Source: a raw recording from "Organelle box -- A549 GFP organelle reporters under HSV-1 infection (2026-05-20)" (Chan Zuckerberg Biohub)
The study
Live A549 human lung adenocarcinoma cells, each well carrying one of eight GFP-tagged organelle markers, were left uninfected or given mCherry-tagged herpes simplex virus 1 (HSV-1) at MOI 3 and imaged on a spinning-disk confocal every 3 h.

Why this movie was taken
It is one of 16 infected fields (well C2) with the MAP4 marker; 9 uninfected fields (well D2) are the control. The collection surveys organelles during infection; nobody chose this field for what it shows. Top left: GFP-MAP4 (microtubules), a maximum projection that may not span the cells' whole depth. Top right: label-free phase reconstructed from brightfield, one plane. Bottom left: viral mCherry, which fills infected cells, one plane. Bottom right: Hoechst (DNA), one plane. There are 8 frames, at 0, 3, 6, 9, 12, 15, 18 and 21 h after virus was added; 0.349 µm per pixel. Contrast is fixed, fluorescence is shown with gamma 0.7, and the brightest parts can saturate. Bleaching, drift and focus are not corrected. Cells can move, divide or detach unseen between frames. Fields of one well may overlap and are not independent replicates.

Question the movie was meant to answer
Do the microtubule marker, cell shape, nuclei and viral mCherry signal change over 21 h after virus is added and, if so, when and in which cells?

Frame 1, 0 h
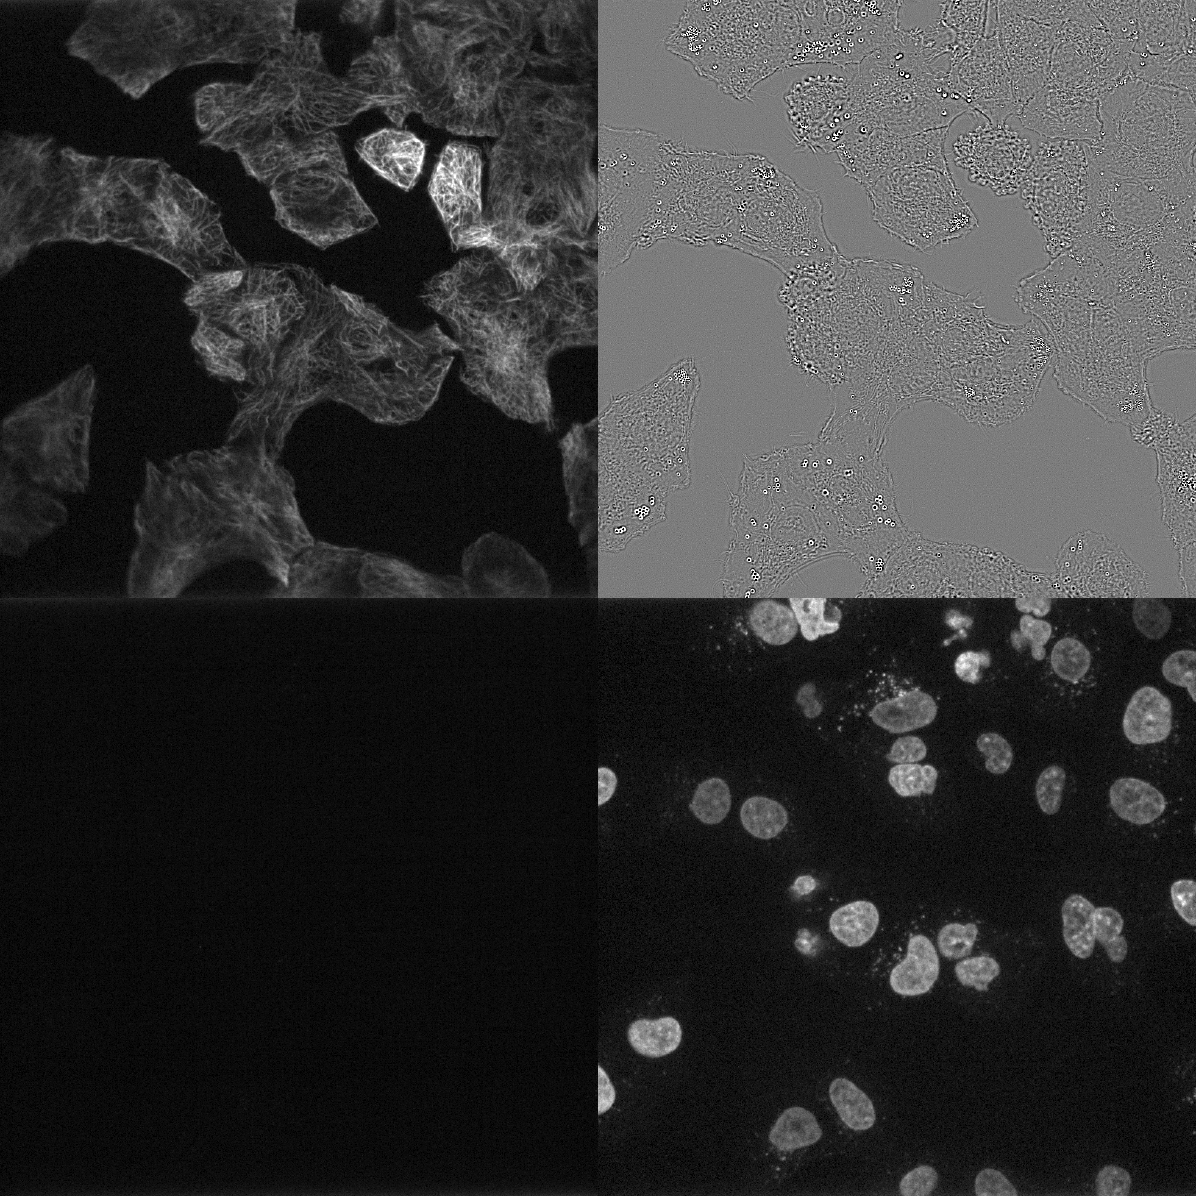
These A549 cells form a patchy epithelial sheet in which microtubules, decorated by GFP-MAP4, organise transport and help maintain cell shape. In other work, incoming HSV-1 capsids ride dynein along these tracks to the nuclear pores and release their DNA into the nucleus. Viral genes are then expressed in a cascade, the genome replicates in nuclear compartments that displace host chromatin, and the microtubule array is often rearranged. At MOI 3 most cells should meet infectious virus if the titre holds for A549, but not in equal doses. The experiment asks which cells come to express the virus, and how their cytoskeleton, shape and nuclei fare.

At 0 h no cell has detectable mCherry, as expected before viral gene expression; this does not show whether particles have already bound. Most cells are flat and spread, joined in islands, with long MAP4-lined filaments crossing the cytoplasm and curving around nuclei. Most nuclei are smooth ovals with textured chromatin. The population is already uneven: a few compact, granular cells have much stronger MAP4 signal, probably from greater thickness or expression, and several nuclei are small, lobed or fragmented. Some of those cells may be stressed or dying, so these features predate any visible infection and cannot later be credited to it.

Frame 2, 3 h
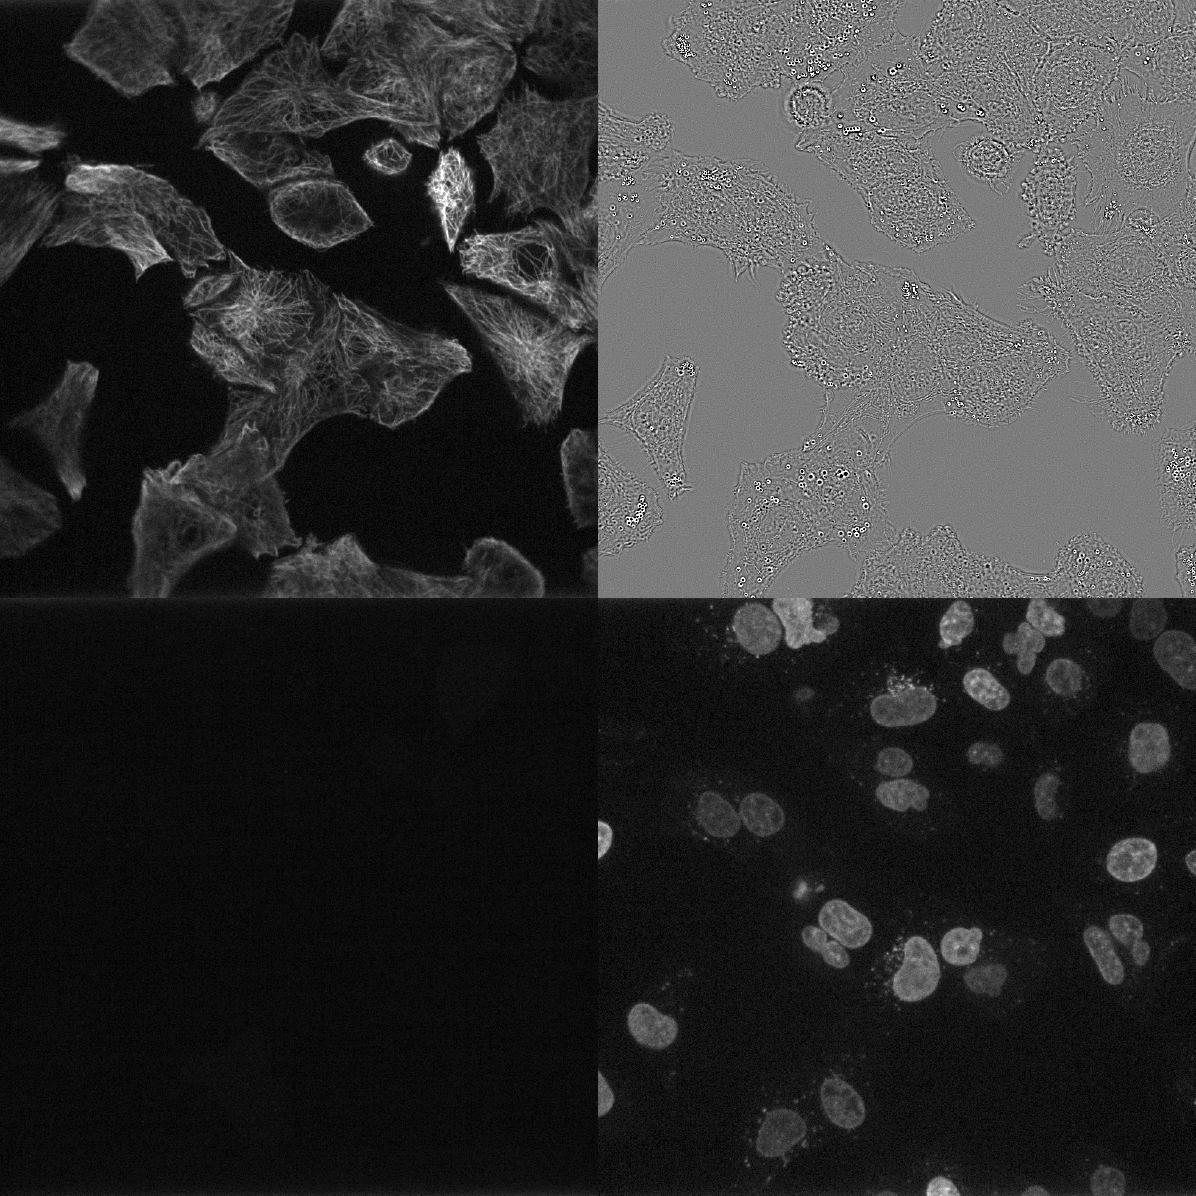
Viral gene expression is just becoming detectable: the lower-central cell, a large upper-right cell and the small round cell below it carry faint, cell-shaped mCherry that was absent at 0 h. The other cells remain at background, which at 3 h fits entry or early infection with too little matured reporter to see, so darkness does not mean uninfected.

The cells have also remodelled. The lower-left cell has drawn in from a broad sheet to a narrow spindle, some right-hand cells have pulled back leaving spiky edges, probably retraction fibres, and the two strongly MAP4-labelled compact cells have become a small round cell, one of the faintly positive three, and a tapered one. Another cell beside the upper island has become spherical, perhaps for mitosis. Long filaments persist in spread cells, with a radial array now distinct in the central island, so the network has not broadly collapsed. Most remodelled cells are still dark, so ordinary migration, handling stress or an early response to virus could each explain them.

Most nuclei remain smooth or lobed with textured chromatin, without the chromatin displacement expected of advanced replication. Hoechst is about a third weaker, which could be focus or bleaching.

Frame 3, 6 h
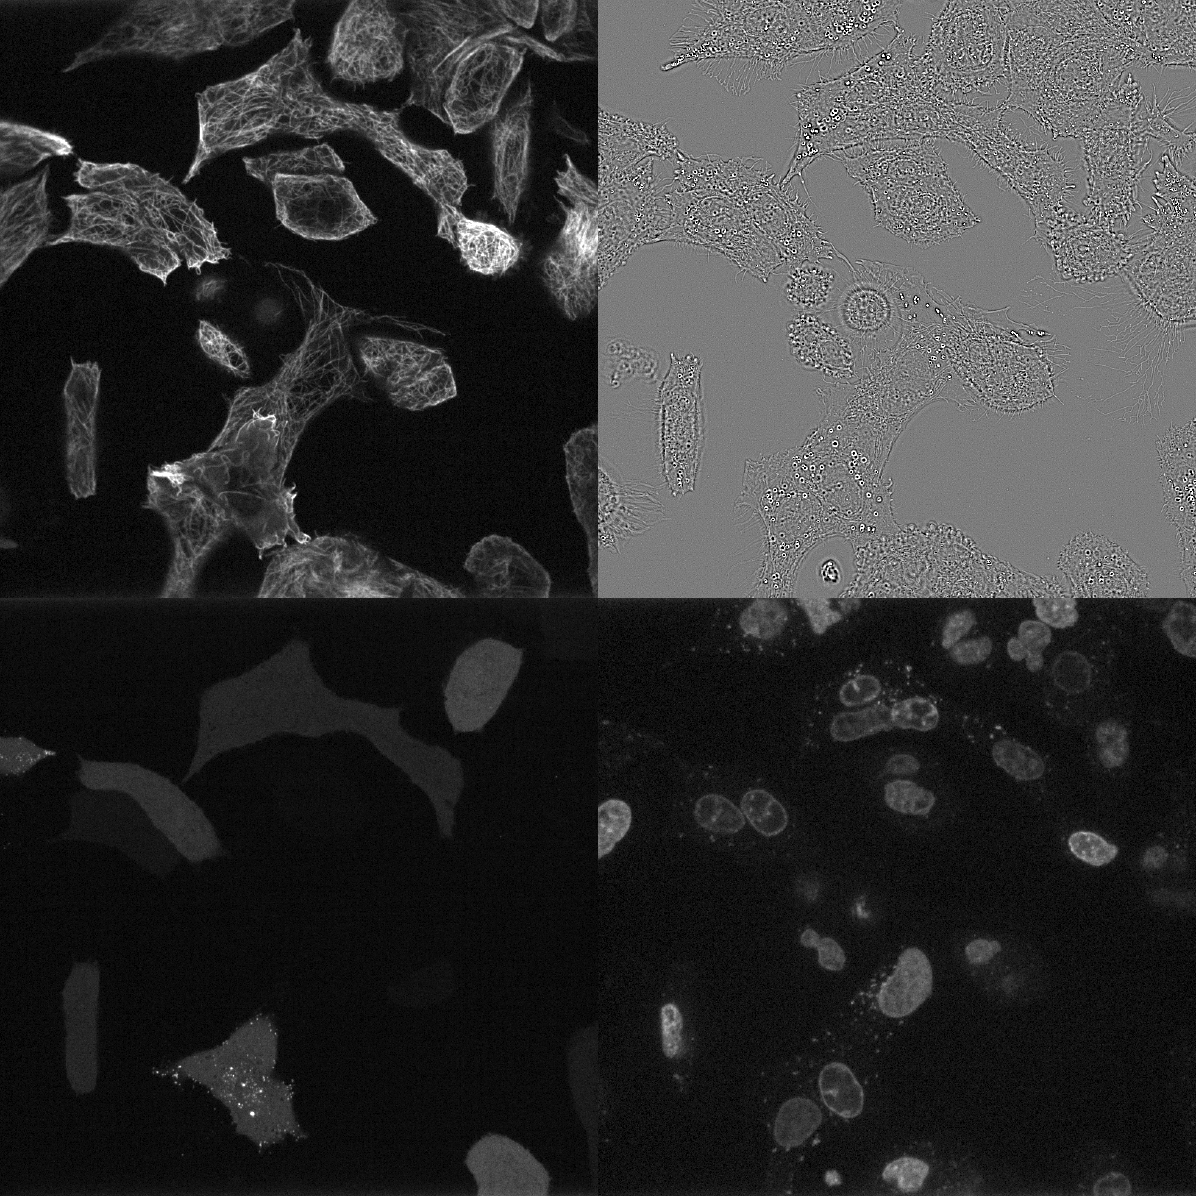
The infected cells have begun strong viral gene expression, but unevenly: mCherry now fills roughly ten cells and is bright in the lower-central and upper-right cells that were faintly positive at 3 h, while neighbours stay dark. Unequal doses or differing replication speed could explain this.

Several mCherry-positive nuclei, including both in the left pair, now carry Hoechst in a thin rim around a paler interior. That fits viral replication compartments pushing host chromatin outward (PMC6832731); the large, mCherry-negative central nucleus stays textured.

In the lower-central cell, which also has bright mCherry puncta, MAP4 is now diffuse, with a few curled filaments and bright bundles at its tips, suggesting network disassembly. In other work the viral protein ICP0 dismantles microtubules once it reaches the cytoplasm (PMC2882321). Yet the upper-right cell, similarly bright, keeps its filaments, so viral expression alone does not set microtubule loss.

Cells also lose ground. MAP4-marked cover falls from about 60% to 48% of the field as the central island breaks up and a large right-hand cell leaves only fibres behind, whereas uninfected fields keep spreading. A spherical mCherry-dark cell replaces the island's radial array, perhaps mitotic or detaching.

The arch holds at least four nuclei within one evenly filled mCherry outline; neighbours have probably fused, although failed division or older multinucleation is possible.

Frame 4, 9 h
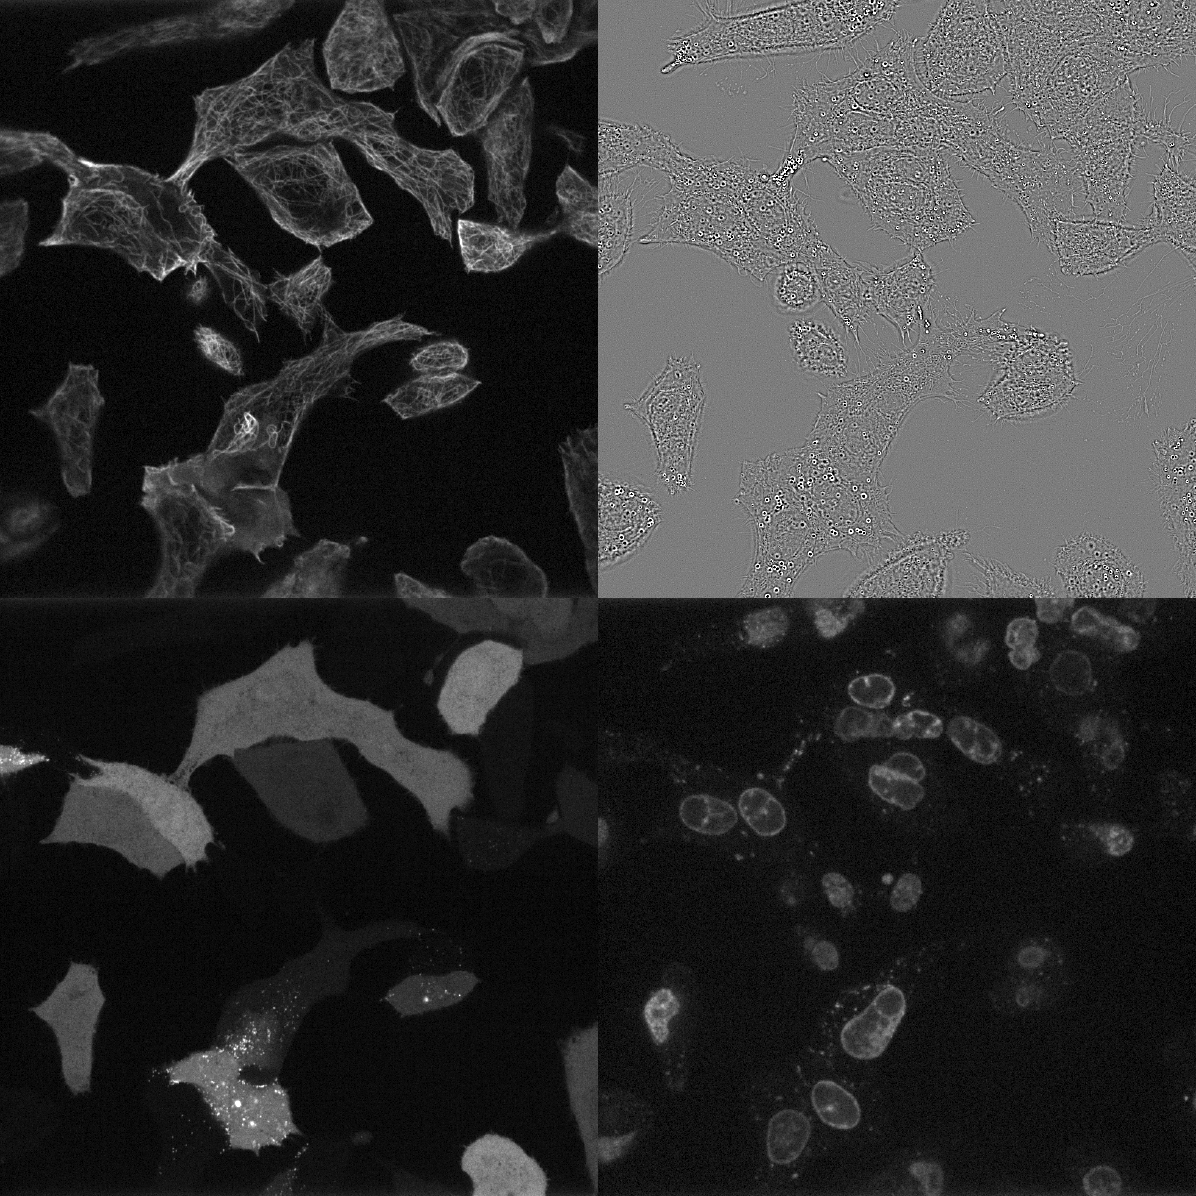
Infection is now advancing within cells and appearing in more of them, though 9 h cannot separate late expression from secondary spread. mCherry rises in cells already positive, becomes clear beneath the arch, and appears weakly in the long central cell, the right tapered cell, a neighbour of the upper-right cell and, barely, the upper elongated cell. Several positive nuclei, including those in the arch, show pale interiors within Hoechst rims, as expected if replication compartments are displacing chromatin. The central nucleus has a rounded domain at one end, either such a compartment or an overlapping nucleus.

Beneath the arch, two cells that had separate MAP4 outlines at 6 h now share one outline and one mCherry level around two apposed nuclei. Fusion is probable, though close overlap could look similar.

Microtubule reorganisation is patchy. The punctate lower-central cell stays diffuse and has lost most tip bundles. MAP4 coils now lie where its upper tip was, within a patch of mCherry and puncta over the long central cell, so they may be left-behind or engulfed tip material instead of that cell's own array. The left pair's mesh thins while MAP4 brightens at its edges; the arch keeps its filaments despite strong mCherry.

The round central cell probably divided: two small, nearly mCherry-dark cells with separate nuclei now lie there. The lower-left cell has respread as its mCherry rose, weakening my earlier suggestion that its narrowing was viral.

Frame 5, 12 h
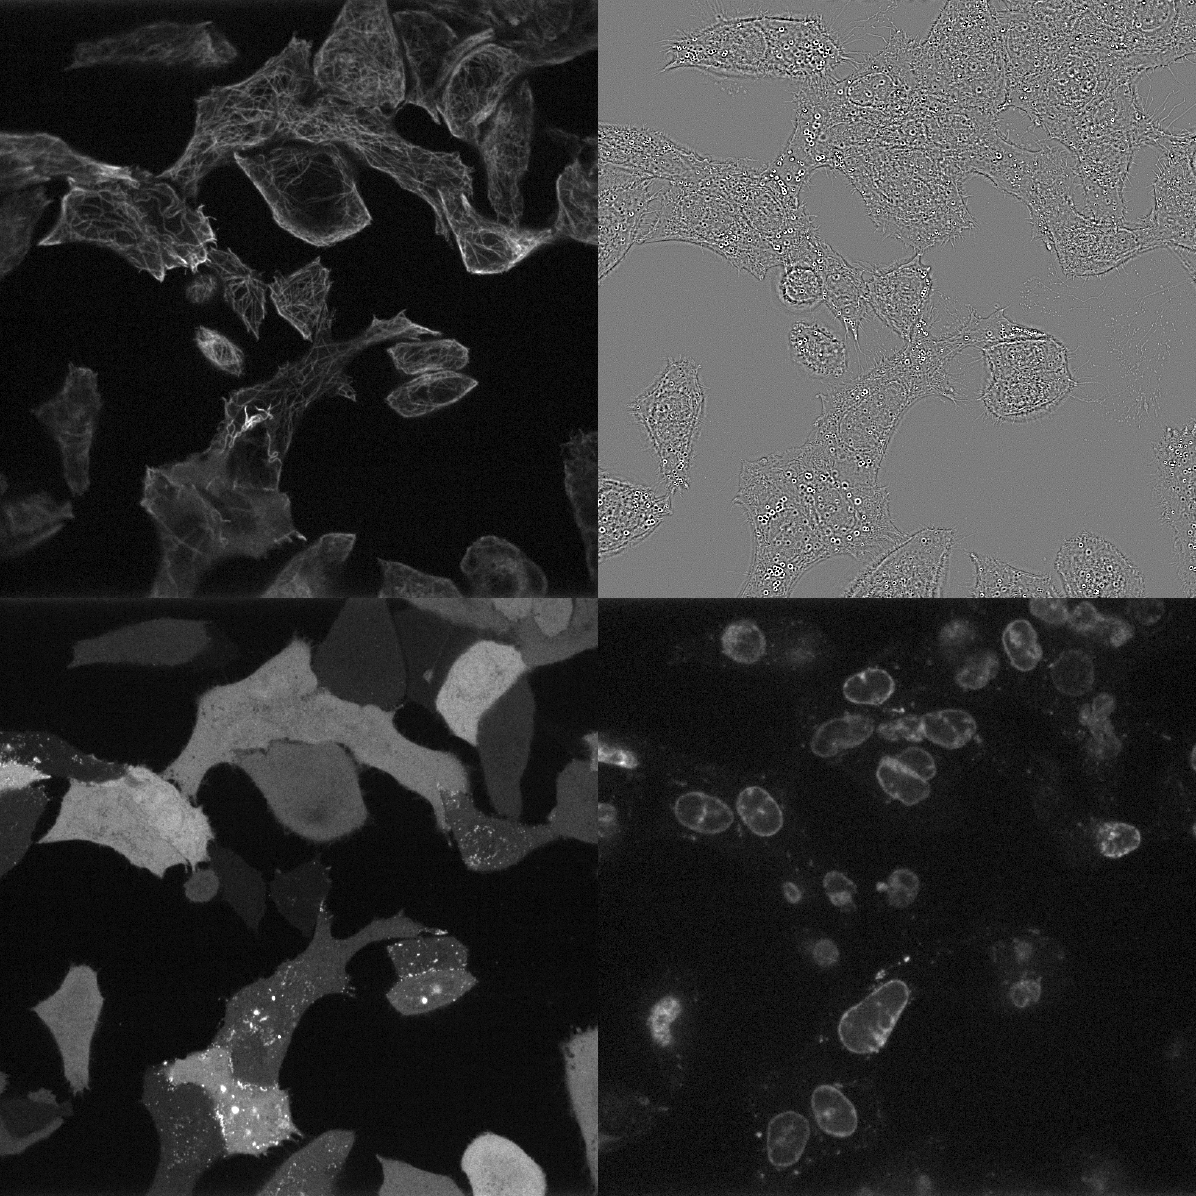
Viral gene expression has reached most cells in the field. The two probable daughter cells and the small round cell beside the left pair are newly mCherry-positive, while the upper elongated cell, the right tapered cell and several neighbours of the arch rise from a barely visible start at 9 h. By 12 h, spread of the first progeny virus is plausible, but slow primary infections could look the same. In the small right-hand pair, the upper cell had puncta before clear diffuse signal, and so did the cell beside the punctate lower-central cell, so the puncta may be material acquired from neighbours. The left pair's levels have nearly equalised, but a faint border remains, so fusion is not shown there.

The long central cell has progressed: its mCherry rises about fourfold, its puncta enlarge, its filament mesh thins around the bright coils, and its nucleus is now mostly one pale interior within a Hoechst rim. The less distinct domain favours a merging replication compartment over an overlapping nucleus.

Microtubule loss is spreading to the lower-central cell's partner, whose MAP4 turns largely diffuse as its own mCherry climbs. The arch keeps filaments and most cells stay spread, so advancing infection has not meant general rounding.

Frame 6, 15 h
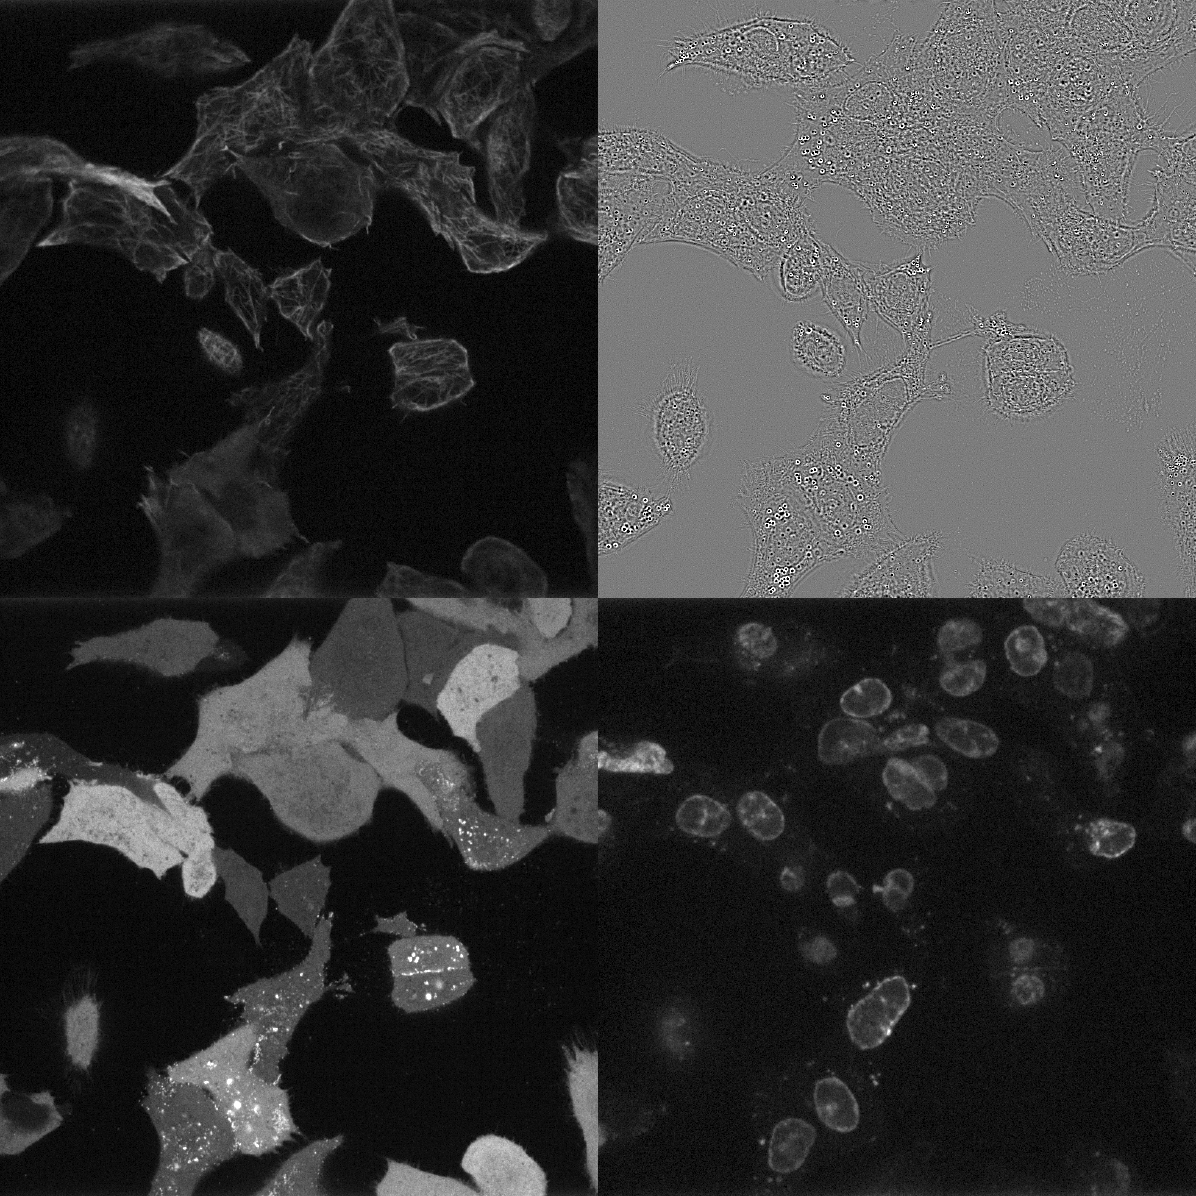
Infected cells are now losing adhesion and microtubule order, but still not uniformly. The long central cell has withdrawn its right-hand arm, leaving an mCherry-positive fragment beside the small pair. The bright MAP4 coils are gone and only part of its mesh remains. The lower-left cell has contracted to about half its 12 h area, an oval ringed by retraction fibres, with faint MAP4 and a blurred nucleus. Late adhesion loss and cytoskeletal damage are likely, although its earlier narrowing and respreading urge caution.

Filaments disappear selectively. MAP4 turns almost wholly diffuse in both cells of the lower-central pair and largely diffuse in the cell beneath the arch, which also rounds its angular outline. Bleaching dims MAP4 everywhere, but the adjoining arch keeps clear filaments in the same projection, so these losses are probably real.

mCherry has drawn closer in the small right-hand pair, whose MAP4 outlines now form one block. The small cell beside the left pair has also brightened nearly to match it. Cytoplasmic mixing by virus-induced fusion is possible, but a punctate border still divides the right-hand pair, and converging expression would look similar. Rimmed nuclei persist, so nuclear breakdown is not general.

